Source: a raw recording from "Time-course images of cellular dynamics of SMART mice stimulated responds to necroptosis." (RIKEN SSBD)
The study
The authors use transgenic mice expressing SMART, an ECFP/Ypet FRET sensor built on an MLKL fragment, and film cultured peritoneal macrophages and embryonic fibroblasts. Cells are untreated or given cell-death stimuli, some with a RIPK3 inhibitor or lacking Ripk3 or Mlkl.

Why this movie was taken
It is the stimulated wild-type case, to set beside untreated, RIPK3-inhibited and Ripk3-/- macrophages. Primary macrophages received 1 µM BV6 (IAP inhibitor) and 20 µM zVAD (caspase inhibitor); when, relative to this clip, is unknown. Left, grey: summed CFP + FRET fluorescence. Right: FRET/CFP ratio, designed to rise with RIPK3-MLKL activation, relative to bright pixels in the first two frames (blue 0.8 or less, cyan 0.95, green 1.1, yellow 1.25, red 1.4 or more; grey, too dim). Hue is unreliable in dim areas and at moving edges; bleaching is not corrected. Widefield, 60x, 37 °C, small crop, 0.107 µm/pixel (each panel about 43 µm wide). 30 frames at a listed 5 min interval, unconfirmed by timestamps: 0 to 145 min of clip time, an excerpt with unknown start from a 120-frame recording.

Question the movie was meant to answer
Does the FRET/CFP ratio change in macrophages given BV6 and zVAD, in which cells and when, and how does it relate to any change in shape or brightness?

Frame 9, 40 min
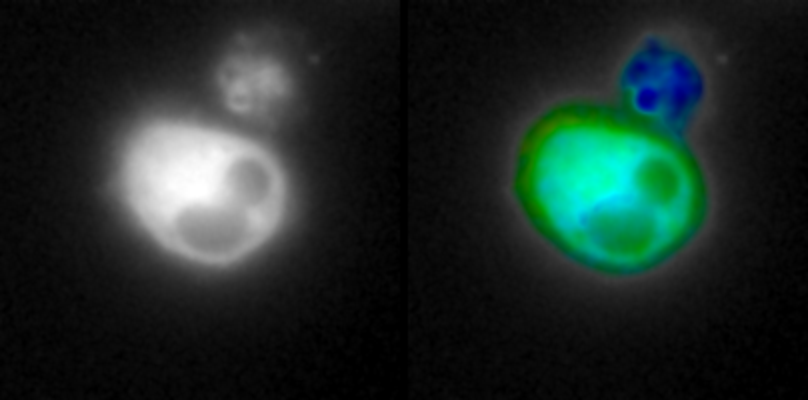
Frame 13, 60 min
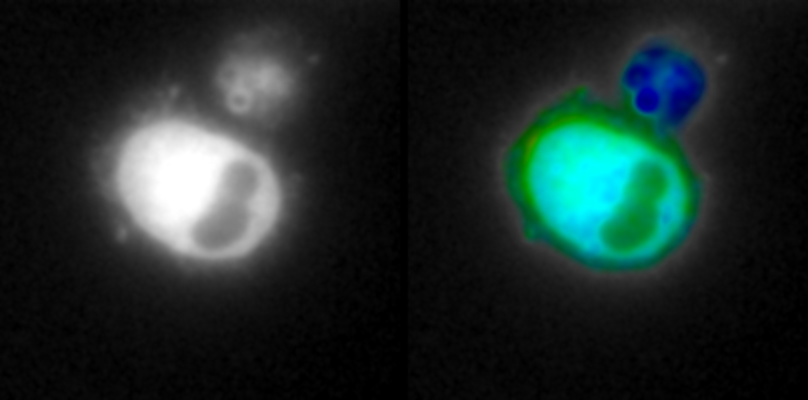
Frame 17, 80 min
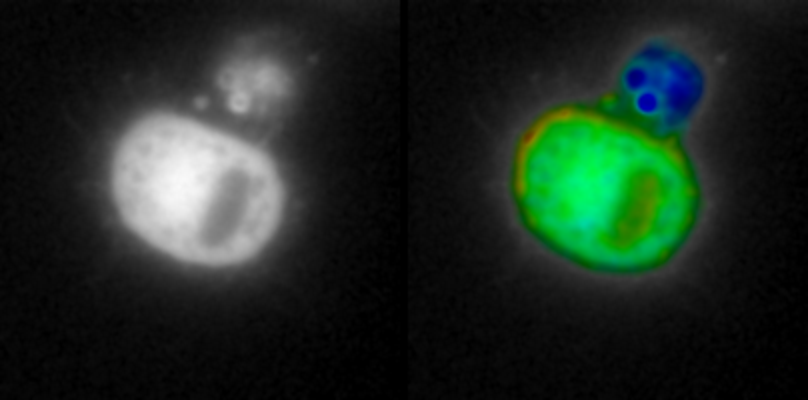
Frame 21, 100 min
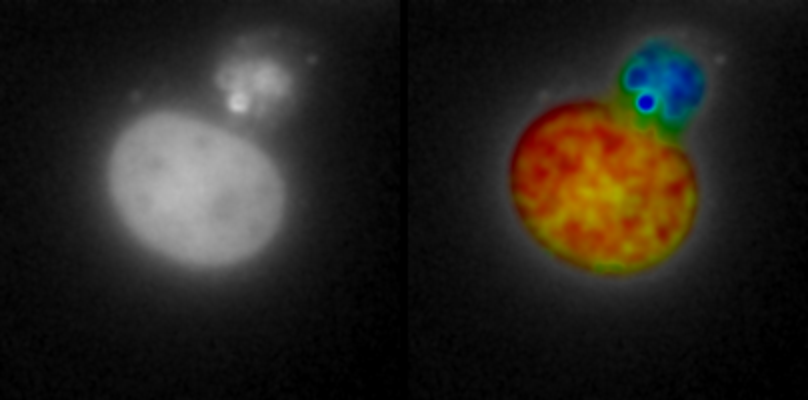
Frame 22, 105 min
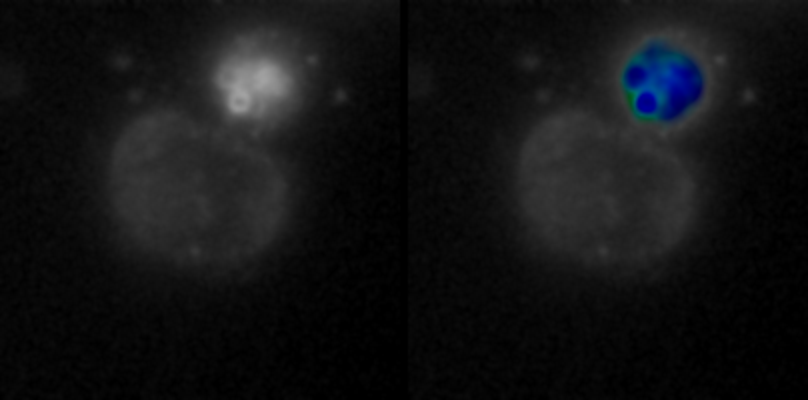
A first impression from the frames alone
A second wave of thin branching projections builds just before the ratio rise, then is lost within one 5 min interval as the cell becomes smooth and wider. Seen: the cell is smooth at 40-45 min, then grows short projections from about 50 min that lengthen and branch up to 70-75 min. By 80 min most are gone, the body is about a tenth wider, and the cytosolic ratio is turning upward (0.97 at 70, 1.0 at 75, 1.05 at 80 min). These projections are thinner and more radial than the broad ruffles of 0-20 min. Established: surface folds and microvilli can supply membrane when a cell swells. Inference: the cell may enter a distinct pre-activation cortical state, and the sudden loss could mark the start of water entry or early low-level MLKL action at the membrane. Alternatives are ordinary renewed ruffling, retraction fibres that snapped, or a focus shift off the coverslip plane.

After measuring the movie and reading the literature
Dying macrophage loses its spikes as it widens
In one of two responding mouse macrophages, a fringe of thin projections lengthened for about 20 to 25 minutes and then mostly vanished within one 5-minute frame, while the cell widened and just after its necroptosis sensor began to rise.

In one of two responding wild-type macrophages given BV6 and zVAD, a fringe of projections lengthened and then largely vanished as the cell widened. What caused this cannot be tested here: there is no volume, membrane or actin marker, no z-stack, and only one event. The control comparison that was possible came out partly against a specific link with necroptosis.

The cell starts with broad ruffles, draws in and is smooth at about 40 min. From 50 min it extends thinner, branching projections, which surround most of the margin at 70-75 min and are mostly gone at 80 min. Mean reach beyond the body goes from 0.6 um at 40 min to 2.2 at 70 min, 1.7 at 75 and 0.5 at 80. Two further measures confirm the loss. The build-up is less certain: reach and pictures show it, but fringe area and projection number do not grow steadily. Part of the loss is the wider body covering the projections' bases: the body radius grows by about 1 um from 70 to 80 min. Faint fibres and specks remain. The neighbour and a fixed speck stay sharp, so there was no large field-wide focus jump.

The widening from 70 to 80 min is about 3.5 to 13% in diameter, depending on the edge rule. The ratio rise is slight at 75 min and clear at 80 min, also among pixels of equal brightness. The loss therefore falls at or just after the first upturn, not clearly before it.

My preferred reading, at about even odds, is that early swelling or spreading covers, takes up or breaks the projections. The coincidence with widening and ratio rise supports it. Against it, the same cell turned smooth at 35-40 min without either. A RIPK3-inhibited cell also lost its small fringe in one interval and stayed smooth for six frames, and an untreated cell showed a partial drop. Smoothing alone is thus not specific. Nor does the build-up mark a special state: the first ruffles reached as far. The second responding cell shows no clear wave, though it is crowded.

The source paper reports the ratio rise and fall; I found no mention of projections in the passages opened. The nearest known result is in necroptotic epithelial cells, where Annexin V-positive protrusions decrease as cells swell near death. What remains new is a single macrophage with thin projections and timing relative to the sensor. Aligning many responders, with inhibited and knockout cells scored the same way and volume and actin markers every 30 s or less, would decide it.

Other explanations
1. Ordinary ruffling that happened to stop then (about 25%). Seen for: the same cell smooth at 40 min; the GSK cell smooth for six frames after a drop of 4.4 to 0.5%; untreated drop of 8.5 to 2.3%. Against: coincidence here with widening and ratio rise. The GSK cell starts with little fringe and a shifting mask, so it is not an equal comparison.
2. Retraction fibres or microvilli left as the body shrank (about 17 to 15.6 um), which then snapped, beaded or retracted (about 20%; could coexist with swelling). For: faint fibres and specks remain. Against: many projections lengthen, branch and change shape to 70 min. Untested: attachment to the dish.
3. Local change of height or focus at this cell's edge (about 5%). Against: neighbour and speck stay equally sharp. For: internal dark spots become clearer from 80 min. No z-stack.
4. Display artefact: rejected as the whole cause of the fringe loss (visible at several gains, three measures) and of the ratio rise (equal-brightness bins).

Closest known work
Nearest: PMC7305196 (passages opened). In epithelial cells in necroptosis, Annexin V-positive membrane protrusions appear 1.5-4.5 h after induction and 'decreased in number as cells swelled near to time-of-death', variously extending, retracting and shedding. Same: protrusions before death that diminish with swelling. Different: bubbles marked by Annexin V, epithelial cells, no SMART ratio. Left as new: thin branching projections on a primary mouse macrophage, lost near SMART onset, in one cell.
PMC9722793 (passages opened): source; ratio course, no projections found.
PMC6203740 (parts opened): SMART in cell lines; ratio and SYTOX; no projections in the part read.
PMC5501695, PMC6551822 (openings only): phosphatidylserine exposure and vesicle release in necroptosis.
PMC11006906, PMC8371123 (openings only): membrane reservoirs; not necroptosis.

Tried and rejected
Field-wide focus drift: neighbour and speck unchanged. Brightness-dependent hue as the whole cause of the ratio rise: rise remains at equal brightness. 'Lasting smoothness is unique to the responding cell', which I wrote in my first version: withdrawn, since the GSK cell stays at 0.5-0.9% for six frames. Projections as a specific pre-death sign: earlier ruffles as long, and smoothing at 35-40 min, in the same cell. Size of the second responder: centres differed between frames and it touches neighbours, so not used.
Could processing or excerpting produce it? Light smoothing, gamma and background subtraction are the same in all frames and do not explain a change between two frames; they could hide dim fibres, so 'gone' means below detection. The 5 min interval hides how fast the loss was. The excerpt hides earlier waves, and the crop limits the cell count. Whether the deposited image is a single plane or a projection is unknown.

